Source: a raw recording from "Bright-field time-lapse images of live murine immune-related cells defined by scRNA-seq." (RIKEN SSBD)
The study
The depositors filmed single live mouse cells, then isolated them with an automated cell picker and profiled them by single-cell RNA sequencing, which gave each cell its type. One set covers three cell lines (T cell, leukemia, hematopoietic progenitor), the other primary blood CD4+ T, CD8+ T and B cells.

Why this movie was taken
It is one of many recordings pairing a cell's appearance over time with its sequenced type. This cell was typed as the hematopoietic progenitor line; the lines were apparently imaged as a mixture (inferred from the file name). No treatment, stimulus or control is recorded; medium, temperature and substrate are unknown. Single greyscale bright-field panel, one focal plane, 20x objective, no reporter: brightness is optical contrast and depends on focus. 30 frames, 1 min apart, 0 to 29 min. The field is 32 x 32 µm, enlarged 4x to 0.08 µm per pixel, with fixed contrast and no frames dropped or averaged. The crop appears re-centred on the cell in each frame (inferred), so travel across the dish cannot be read.

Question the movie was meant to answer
No specific question is recorded; what do this cell's outline, shape and internal contrast look like over 29 min, and do they change?

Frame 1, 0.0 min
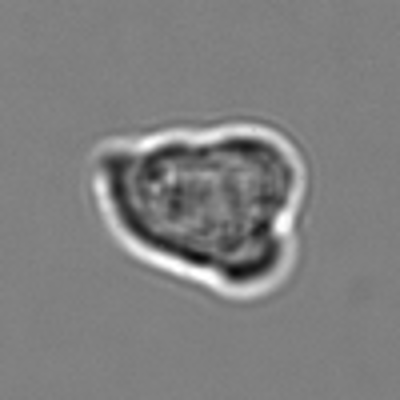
The subject is a single mouse hematopoietic progenitor-line cell, a proliferating blood precursor that grows loosely attached or in suspension. Beneath its membrane lies a thin actin cortex whose myosin motors pull it taut. In related blood cells, a uniform cortex rounds the cell up, local actin polymerisation pushes out lobes and ruffles, and weak spots in the cortex let pressure inflate blebs. The nucleus usually fills much of such a cell, leaving limited cytoplasm for mitochondria, vesicles and granules. With no stimulus recorded, the movie follows how this machinery reshapes the cell unprompted over half an hour, before sequencing assigns its identity.

At the start the cell is not relaxed into a sphere. It measures roughly 18 by 14 µm with its halo and holds a lopsided outline, with a pointed corner at one end and, at the other, a rounded lobe set off by a sharp notch, so cortical tension or protrusion is uneven around its edge. The lobe could be an actin-driven protrusion or a bleb; one frame cannot tell. The continuous, sharp border and textured interior suggest an intact cell. Small high-contrast spots near the pointed end are probably vesicles or granules, but no nuclear boundary can be assigned confidently in this unlabelled view.

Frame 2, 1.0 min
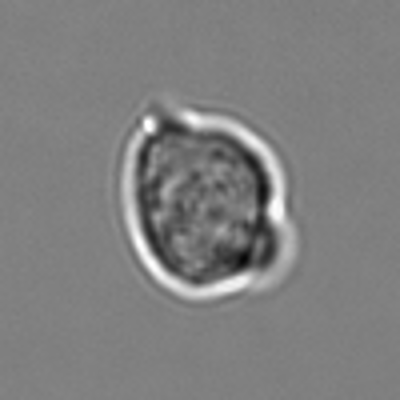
Within a minute the cell has pulled most of its body into a smoother oval of about 17 by 13 µm, counting its halo and a short tip, so its cortex is actively remodelling. The long flank has bulged from nearly straight to convex and the broad lobe has given way to a small cap, as expected if myosin tension draws protruding cytoplasm back into the body. Simple rotation does not explain this: the pointed corner and the lobe have shifted in opposite directions around the edge, unless they are new structures.

The remaining cap, about 6 µm across with its halo, has a fainter rim and is partly divided from the body by a dark line. That would fit a bleb, with old cortex left at its base, but a thin actin ruffle lying out of focus could look the same. At the opposite end, a short, faint tip persists or has re-formed. The granule-like spots no longer cluster there; they may have moved or left the focal plane.

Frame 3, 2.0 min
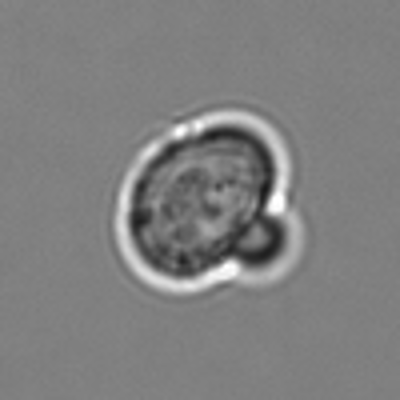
The cell is now pushing out a rounded bleb where the shallow cap sat a minute ago. The lobe is about 6.5 µm across with its halo, and its clear interior has deepened to about 3 µm, with a smooth, curved edge, a notch on each side and a dark line across its base. Its interior looks clear while the body stays textured, so fluid cytoplasm has probably entered ahead of organelles. This favours pressure-driven inflation over a thin actin ruffle: myosin squeezes the body, and membrane yields where it has detached from the cortex or the cortex is weak. In other cells a bleb stops expanding after about 10–30 s and is pulled back over 1–2 min [PMC4632591], so this may be a fresh bleb at the same weak site rather than the 1-min cap still growing.

Meanwhile the pointed tip at the opposite end has disappeared, leaving two small bright spots on a nearly smooth flank. The body remains a compact oval, but its long axis has tilted, through reshaping, rolling or both. Dark, granule-like material now lies mainly along its edge near and beside the bleb, though a focus shift could contribute.

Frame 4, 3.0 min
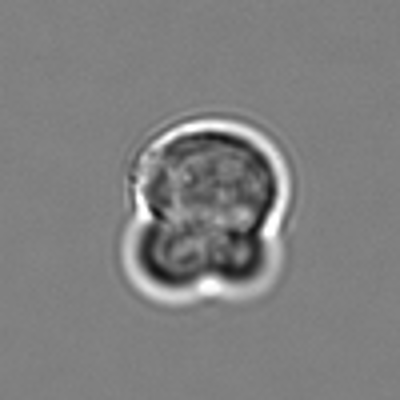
The cell is now displacing much more of its contents into protrusions: two broad, rounded lobes, about 7 and 6 µm across with their halos, sit side by side where one small bleb stood against the body. The smaller lobe still has a dark line across part of its base and could be the earlier bleb enlarged, while its larger neighbour is probably new; at one frame per minute, I cannot rule out that both are new. The cleft between them may mark where membrane stays anchored to cortex.

Both lobes now contain textured material, and the larger opens widely into the body, so organelles have probably followed the fluid through a weakened or dismantled cortex. The main body has shortened into a cap, consistent with myosin squeezing cytoplasm forward. A rough, speckled patch has replaced the smooth flank bearing two spots, perhaps membrane folding as that cortex contracts. Vigorous motile blebbing and early apoptotic blebbing remain possible. Retraction alone will not decide between them: in human embryonic stem cells apoptotic blebs also retract, in about 64 s on average against 22 s for dynamic ones [PMC6414319].

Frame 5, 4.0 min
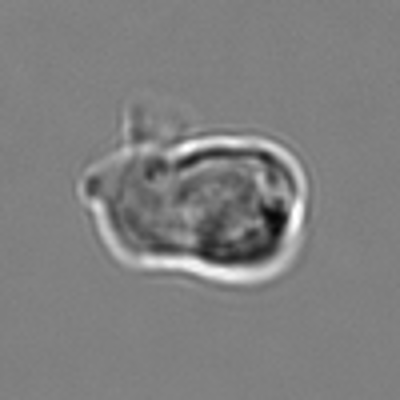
The cell has reabsorbed or merged its two lobes and stretched into an elongated body, about 18 by 12 µm with its halo. Both deep clefts are gone, leaving at most a shallow waist along one flank. Cortex has probably re-formed under the bleb membrane and myosin has drawn the contents together, though rolling between frames prevents tracing either lobe. Losing the lobes without visible fragments, while keeping a sharp border, argues only mildly against apoptosis, because apoptotic blebs can retract too.

The cell also shows a different kind of protrusion: a faint, straight-edged sheet about 3–4 µm long projects beside a tapered end tipped by a small dark spot. It rises from roughly the side that earlier carried the pointed corner and the speckled patch, away from where the blebs formed, so that side may be specialised for thin protrusions. Its low contrast suggests very little cytoplasm, fitting an actin-built ruffle or lamella better than a pressure-filled bleb. The opposite end is blunt and holds a dark, irregular patch, perhaps crowded organelles or folded membrane. The cell therefore looks polarised, but which end leads is unknown.

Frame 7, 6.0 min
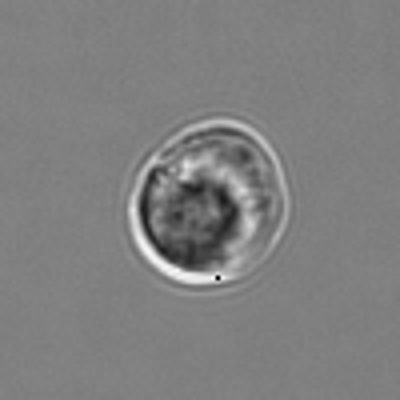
The cell has withdrawn its protrusions and rounded up. By 5 min the elongated body had shortened and the faint sheet had given way to a narrow, forked spike about 3 µm long on a tapered base; by 6 min no projection remains and the outline is a nearly smooth oval, about 13.5 by 12.5 µm with its halo. Actin in the sheet probably collapsed or bundled before the spike was drawn in, though a ruffle turned edge-on could also look like a spike. Cortical tension has apparently evened out. This return to a smooth, intact outline counts against progressive apoptotic breakup.

Inside, dense, textured contents now lie to one side as a roundish region 7–8 µm across, perhaps the nucleus with crowded organelles. A paler crescent with a weaker rim covers the other side. It may be thinner, spreading cytoplasm or a broad, shallow bleb, although tilt or focus could contribute. The sharp black dot on the rim is a saturation artefact, not a granule.

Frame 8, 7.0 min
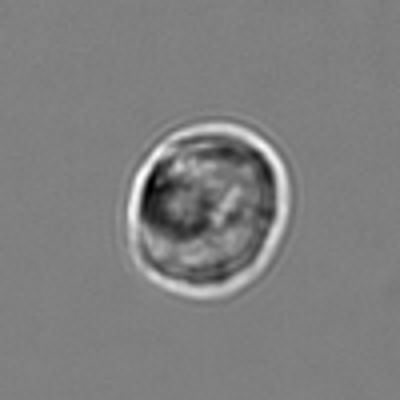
The cell stays rounded for a second minute: it remains a compact oval, about 13 by 14 µm with its halo, and puts out no new bleb or sheet. The burst of protrusion has paused, probably because continuous cortex now carries tension more evenly around the body. The pale crescent's weak rim has become as strong as the rest, so that side has probably thickened and rounded up. A change in tilt or focus could also even out the rim. Slightly flattened stretches along the flanks suggest the tension is not perfectly uniform.

Inside, the contents have rearranged or rolled. The dark region has shrunk to 5–6 µm and lies against one flank, while textured cytoplasm fills much of the rest. A nucleus would not normally shrink that much in a minute, so my tentative nuclear reading at 6 min is weakened; clustered organelles or a different optical section fit better. Fine lines beneath the edge may be membrane folds, but diffraction could produce them too.

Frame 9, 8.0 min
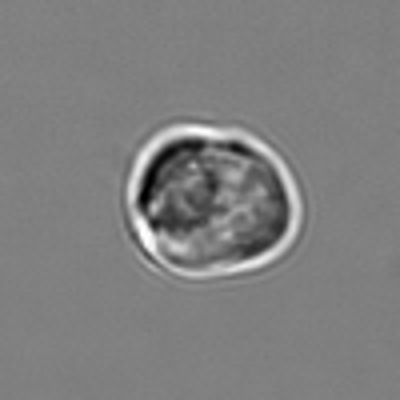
The cell's two-minute rounded pause is ending, as cortical tension becomes uneven again. The near-round outline has become a lopsided oval, about 14 by 12.5 µm with its halo, now longest roughly across its former long axis and narrowing toward one end. A darker internal region remains beside the same flank, though less distinct, so reshaping probably contributes more than wholesale rolling.

Two shallow kinks now bracket a smoothly bulging stretch of edge, 8–9 µm across. Beneath it lies a dark, nearly featureless crescent about 1 µm deep, separating the rim from the textured contents. This could be a broad, shallow bleb, with fluid entering before organelles and the kinks marking firmer membrane anchorage; a steeper cell edge or focus shift could also create the crescent. The rim beside one kink is brighter and straighter, perhaps folded or contracting cortex. The border remains continuous, and no fragments are visible.

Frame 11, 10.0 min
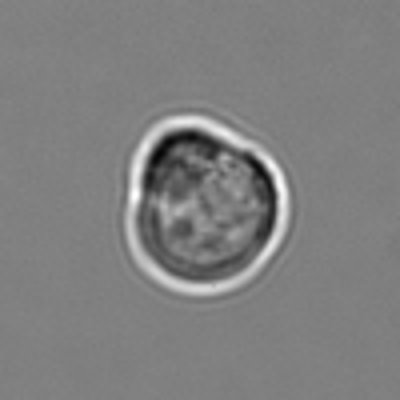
The cell pulls in one bulge, rounds up briefly, then swells out again on the same side, so its cortex seems to be cycling between contraction and yielding. By 9 min the 8-min bulge had flattened into a bright, straight stretch about 5 µm long over dark contents, leaving a nearly round cell about 14 by 13 µm with its halo. Myosin probably contracted re-formed cortex there. By 10 min a broad lobe, about 10 µm across and 4 µm deep, rises between two shallow kinks, stretching the cell to about 14.5 by 13 µm. Its width and textured interior suggest that the body's contents move with it, rather than fluid filling a small bleb, though rolling could have brought another region into profile. The dark contents stay beneath this same stretch of edge from 8 to 10 min, which makes large rolling less likely.

A dark crescent lines this lobe but also the neighbouring flank, so the crescent at 8 min is weaker evidence for fluid entry than I suggested; edge steepness could explain both. The opposite side is smoothly rounded, with fine concentric lines that may be diffraction. The border remains intact and nothing is shed.

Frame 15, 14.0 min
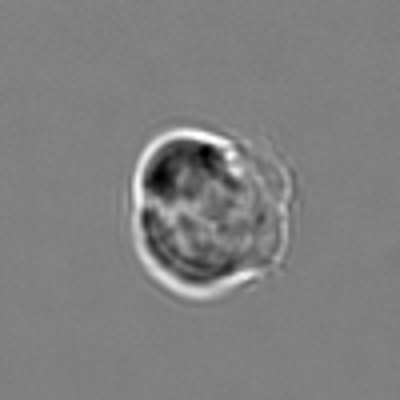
The cell pulls in its broad lobe, then spreads a thin margin from a different part of its edge, switching from bulky bulging to flatter protrusion. The lobe persists at 11 min as the body becomes roughly triangular. By 12 min it has narrowed to a cap about 8.5 µm across with its halo, holding the dark contents that have lain on this side since 8 min between two indentations, as if cortex were tightening around its base. At 13 min the body is nearly oval, though a blurred outer rim suggests some of the lobe lies out of focus rather than fully withdrawn.

By 14 min a pale, scalloped margin about 3 µm deep spans roughly 10 µm of edge. Fine internal lines suggest folds, so branched actin is probably driving a ruffling lamella, as suspected at 4 min; shallow adjoining blebs remain possible. Focus alone is unlikely, because the rest of the rim stays sharp. The dark contents keep their place while the margin opens well to one side of them, so the cell is unlikely to have simply rolled. Two bright spots where the margin joins the body may be folded membrane or vesicles. No detached fragments are visible.

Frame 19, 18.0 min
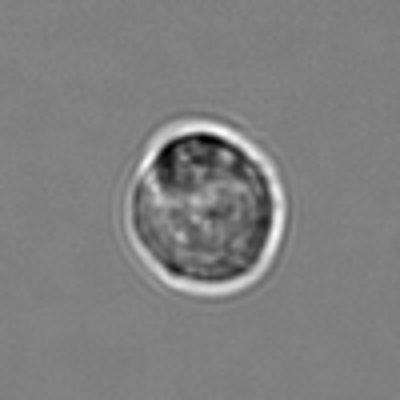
The cell runs through another cycle of withdrawal, protrusion and rounding, while one side keeps its distinct contents. By 15 min the scalloped margin has gone and granular cytoplasm fills that side under a thin rim; by 16 min the same region bulges broadly between shallow kinks. At 17 min the cell turns angular. Two corners mark the recently active side, one with a faint, blurred patch beyond it that may be an out-of-focus sheet, and a third, rounder corner bulges over the dark contents under a broad, blurred rim, so thin and bulky protrusion occur at once. Straight or slightly concave edges join them, as cortical tension between local attachments or actin-stiffened ridges could produce. Within another minute the corners are gone and the cell is a compact oval, about 14.5 by 13 µm with its halo.

The dark cap has stayed on the same side since 8 min, roughly a third of the way round the edge from the margin active at 14–17 min, and beside a recurring furrow, so wholesale rolling is unlikely. It may hold crowded organelles, suggesting a polarity of contents that outlasts the individual protrusions. The textured, roundish region beside it, 9–10 µm across at 17 min, could be the nucleus, though arcs around it may be diffraction. No fragments are visible.

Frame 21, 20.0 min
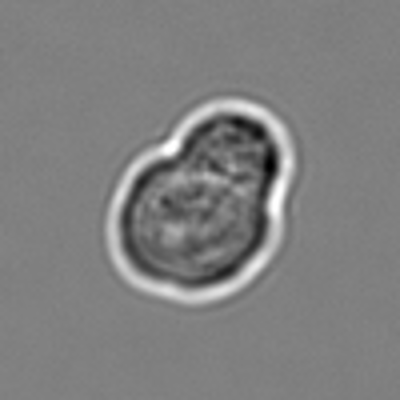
The cell breaks its symmetry again, this time by pushing a large lobe out of the side with the dark cap, which had already bulged at 10–13 and 17 min. At 19 min the cap bulges beside the recurring furrow, now a sharp notch, while the other flank stays smooth. By 20 min a second indentation makes a waist about 11 µm wide including halo, and the cell is about 18 µm long. Cortex is probably contracting around this waist while the cap region yields or is pushed out by actin.

The lobe is textured and dark-edged from the start, so organelles probably moved with it, unlike the clear bleb at 2 min. The roundish region in the larger body, bounded by an arc near the waist, may be the nucleus staying behind. In migrating T lymphoblasts, microtubules and their organising centre turn toward the rear uropod, and primitive blood cells also form uropods [PMC2794375]; this lobe could be one, or a new front, since travel is unreadable. Early division looks less likely with such a broad, one-sided lobe, but isn't excluded.

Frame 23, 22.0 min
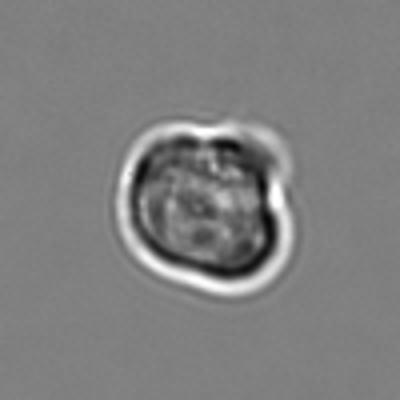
The cell tightens the waist around its lobe, then draws the lobe largely out of view within a minute, so division now looks unlikely. At 21 min the waist narrows from about 11 to 9 µm including halo and the lobe becomes a rounder knob. A contracting cortical ring at its neck would explain this, before the neck relaxes or tension returns contents to the body.

Also at 21 min, a small forked or folded projection, 2–3 µm long, interrupts the rim at the opposite end. Actin may be building a ruffle there, fitting a front opposite a uropod-like lobe, but a retracting membrane fold is equally plausible. It is gone by 22 min.

By 22 min the cell is compact, about 15.5 by 14 µm with its halo. Two indentations flank a blurred flap where the lobe was. The flap may be the lobe partly retracted, the lobe tipped above or below the focal plane, or a new ruffle, so full reabsorption is not shown. Bright specks beneath may be folded membrane. Dark spots 1–2 µm wide inside could be nucleoli or vesicles.

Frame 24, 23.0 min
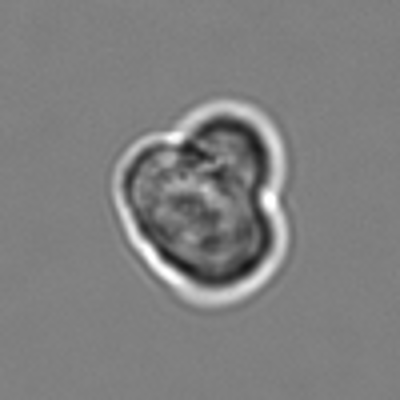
The cell pushes its lobe out again at the site of the blurred flap, so this stretch of cortex remains primed to yield or protrude. The lobe now stands about 10 µm wide and 5 µm deep including halo, with a sharp rim and textured contents, indicating that organelles fill it. So quick a return fits a lobe that had only partly retracted, or had tipped out of focus, as well as it fits a new one.

One notch stays nearly in place, where it has been since 20 min, while the other lies farther along the edge and continues inward as a dark cleft about 3–4 µm long beside fine bright lines. Cortex contracting at the neck probably folds membrane there, leaving the rest of the neck open. The flank across the body has straightened, perhaps under tension.

The steady notch argues against much rotation of the cell. Dark patches remain in the larger body, as nucleoli in a nucleus excluded from the lobe or vesicles would, but they cannot be matched one to one with the spots at 22 min.

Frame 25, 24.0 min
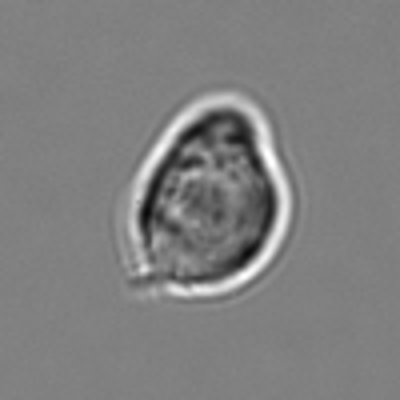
The cell draws its lobe into a tapered end while opening a thin protrusion on nearly the opposite side, so it again looks polarised. The deep cleft and one notch are gone, and only a shallow concavity marks the old neck, leaving a pear-shaped body about 16 by 13 µm with its halo. The constriction has probably relaxed, letting lobe and body merge. A dark, curved patch about 2 µm long near the lobe's base may be the last of the membrane fold.

At the opposite corner, near the flank that had straightened, the rim is interrupted by a faint, narrow projection 2–3 µm long with a bright spot at its base. Such low contrast fits an actin-built ruffle or folded sheet better than a bleb, though a retraction tip is possible. Its resemblance to the 21-min projection strengthens the front-and-uropod idea, but direction remains unreadable.

Small dark granules lie between the tapered end and a roundish central region, perhaps the nucleus, although its concentric arcs may be diffraction.

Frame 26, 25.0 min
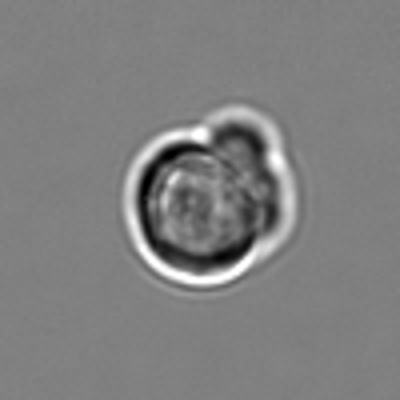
The cell abandons its pear shape within a minute, rounding its main body to about 12.5 µm with its halo while two blebs swell side by side where the tapered end and adjoining flank had been. One stands about 6 µm wide and 3 µm tall; its neighbour is longer but only 1-2 µm deep. Their rims are fainter than the body's, and a dark line across their bases continues the body's curve, as expected if membrane has lifted off and left the old cortex behind. Myosin squeezing the rounded body would supply the pressure. The taller bleb looks less textured than the body, which fits fluid entering first, although lobes lying above or below focus could look similar.

The thin projection opposite has gone and the rim there is smooth, so the front-and-uropod polarity I suggested was short-lived at best. The recurring activity on this side fits a persistently weak or contractile cortex better. No fragments are visible.

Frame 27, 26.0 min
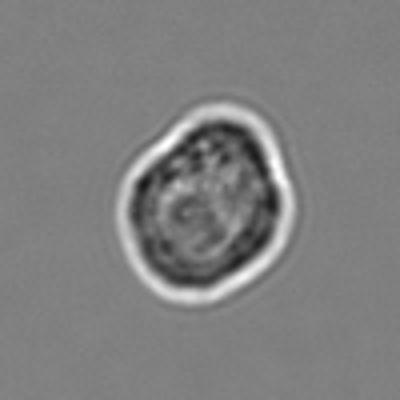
The cell merges both blebs with its main body within a minute, and organelles now occupy the region leading into the taller one. The dark line across the bleb bases is gone and the sharp notches have softened to flat or barely concave stretches, leaving one continuous, blunt-cornered body about 16.5 by 13.5 µm with its halo. The old cortex at the bases has probably been dismantled while new cortex formed beneath the bleb membrane, so the blebs were absorbed into a broader cell rather than simply pulled back.

Several dark granules, about 1 µm or less, lie between the former taller bleb and a roundish, arc-bounded region that may be the nucleus. This fits organelles following fluid while the nucleus stays behind, as suggested at 3 min. The main body's rim and dark inner band have weakened, perhaps because it flattened as its contents spread, although focus could contribute. The flank next to the shallower bleb's former base is nearly straight, while the side truly opposite the blebs stays rounded, so tension remains uneven. The sharp border and absence of fragments still argue against apoptotic breakup.

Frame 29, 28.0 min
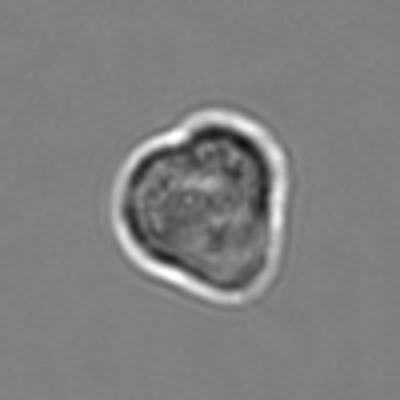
The cell keeps one furrow while shifting its protrusive activity across the body. By 27 min the former bleb region has broadened into a textured lobe as the flat stretch on one side fills out, while the other sharpens into a notch, leaving an oval about 16 by 13 µm with its halo. The notch stays in place at 28 min but becomes somewhat shallower, suggesting anchored cortex or a contractile band whose pull varies, rather than a passing fold.

Between 27 and 28 min, a tapered end about 5 µm wide pushes out roughly opposite the notch, from the flank that was nearly straight at 26 min. Its paler, less granular contents and weaker rim suggest fluid moving ahead of organelles into a bleb, or a thinner actin-driven protrusion. Contents displaced toward this end could also have eased the notch. Nearly straight flanks leading to it fit cortex under tension. Activity is therefore less confined to one weak side than I proposed at 25 min.

The arc-bounded region, still clear at 27 min, is lost by 28 min; a nucleus could have tilted or left focus, but the arcs remain weak evidence for one.

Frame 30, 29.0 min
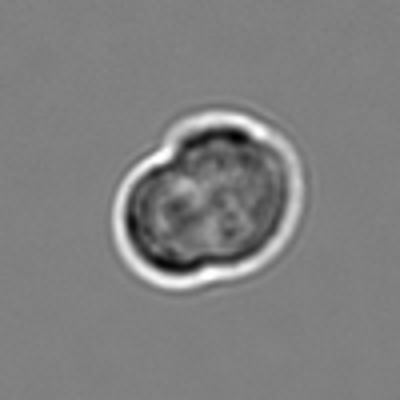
The cell draws its tapered end back into the body within a minute and tightens across its middle, so contraction again replaces protrusion. The persisting notch deepens again, to about its 27-min depth, and a shallower indentation appears opposite, making a waist about 11.5 µm wide in a body about 16 µm long with its halo. This strengthens the case for contractile cortex at the notch, perhaps now extending as a partial band. A low bulge, about 8 µm across, rises beside the notch over a dark crescent, so nearby cortex is probably yielding under the same pressure.

Two broad halves could suggest early cleavage, but the waist at 20–21 min relaxed, and no separated chromosome masses are visible. This waist shares the notch side with the earlier one but its second indentation lies elsewhere, so it is not a fixed ring. Dark spots in both halves may be nucleoli or vesicles.

The recording ends with the cell still remodelling, its border intact and no fragments visible. Over 29 min it repeatedly protruded, contracted and rounded, sending its bulky lobes from one side for much of 19–27 min without settling into a stable front, which fits a live, motile-type blebbing cell better than apoptosis.

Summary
This hematopoietic progenitor-line cell keeps reshaping itself, probably through a contest between myosin tension, which rounds the cell and raises pressure, and places where cortex yields or actin pushes outward. Starting lopsided (0 min), it inflates a clear bleb (2 min), then two textured lobes (3 min), and absorbs them into an elongated body bearing a thin sheet (4 min). It rounds up at 6–7 min, bulges broadly at 8–12 min and spreads a scalloped, probably ruffling margin at 14 min. After turning angular (17 min) it becomes compact (18 min), then forms a lobe whose neck tightens (20–21 min), shrinks or leaves focus (22 min) and re-emerges (23 min). It becomes pear-shaped with a thin projection (24 min), raises paired blebs (25 min) and merges them with the body (26 min). A tapered end comes and goes (28–29 min), leaving a waisted cell. No front persists throughout, but activity is not random: bulky lobes rise over the same dark contents at 10–13 min and return to one side for most of 19–27 min. The intact border, the absence of visible fragments and repeated recovery favour motile-type blebbing over apoptosis, though no death marker was used.

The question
The movie answers clearly for outline and shape: both change, often within a minute. The outline moves between lopsided (0 min), nearly round (6–7 min), scalloped (14 min), pear-shaped (24 min) and waisted (29 min), usually about 14–18 µm long including halo.

It answers only partly for internal contrast. A roundish dark mass (6 min) is followed by dark contents that stay on one side from about 8 to 18 min while the outline changes, and then by scattered granules (24 min). Rolling, tilt and focus cannot be fully separated from organelle movement, and no nucleus is confidently identified. The behaviour does not look like a signature of the line: three other progenitor-line cells in the same dataset stayed compact with small corners, their length rarely more than about 1.2 times their width (about 1.4 here), whereas one leukemia-line cell showed lobes, thin spikes and a similar dark cap. These are too few cells for a rate.

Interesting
1. Clear blebs may become cell body. Textured contents fill lobes within a minute of clear or less textured blebs (2–3, 25–26 min), suggesting fluid enters first and organelles follow as the old cortex dissolves. Tentative: elsewhere a bleb expands in 10–30 s and retracts in 1–2 min [PMC4632591], so successive blebs could be mistaken for one. Test with membrane, F-actin and mitochondrial markers at about one frame per second.

2. A constriction recurs without completed division. Waists at 20–21 and 29 min share a notch on about the same side, also clear at 19, 23, 25 and 27–28 min, but their second indentations differ. That suggests one persistently contractile or anchored patch rather than a fixed ring. Sure of the indentations, unsure of the mechanism, or that it is the same membrane; the last waist's outcome was not filmed. Test with myosin and DNA reporters, Rho-kinase inhibition and longer recording.

3. The cell may alternate or combine bulky lobes with thin actin sheets (4, 14, 17, 24 min), perhaps as its balance of contractility and actin branching shifts. Tentative, since focus affects thin structures. Test with three-dimensional actin imaging and Arp2/3 inhibition, which should remove sheets and favour blebs, as Arp3 knockdown does in T cells [PMC7028084].

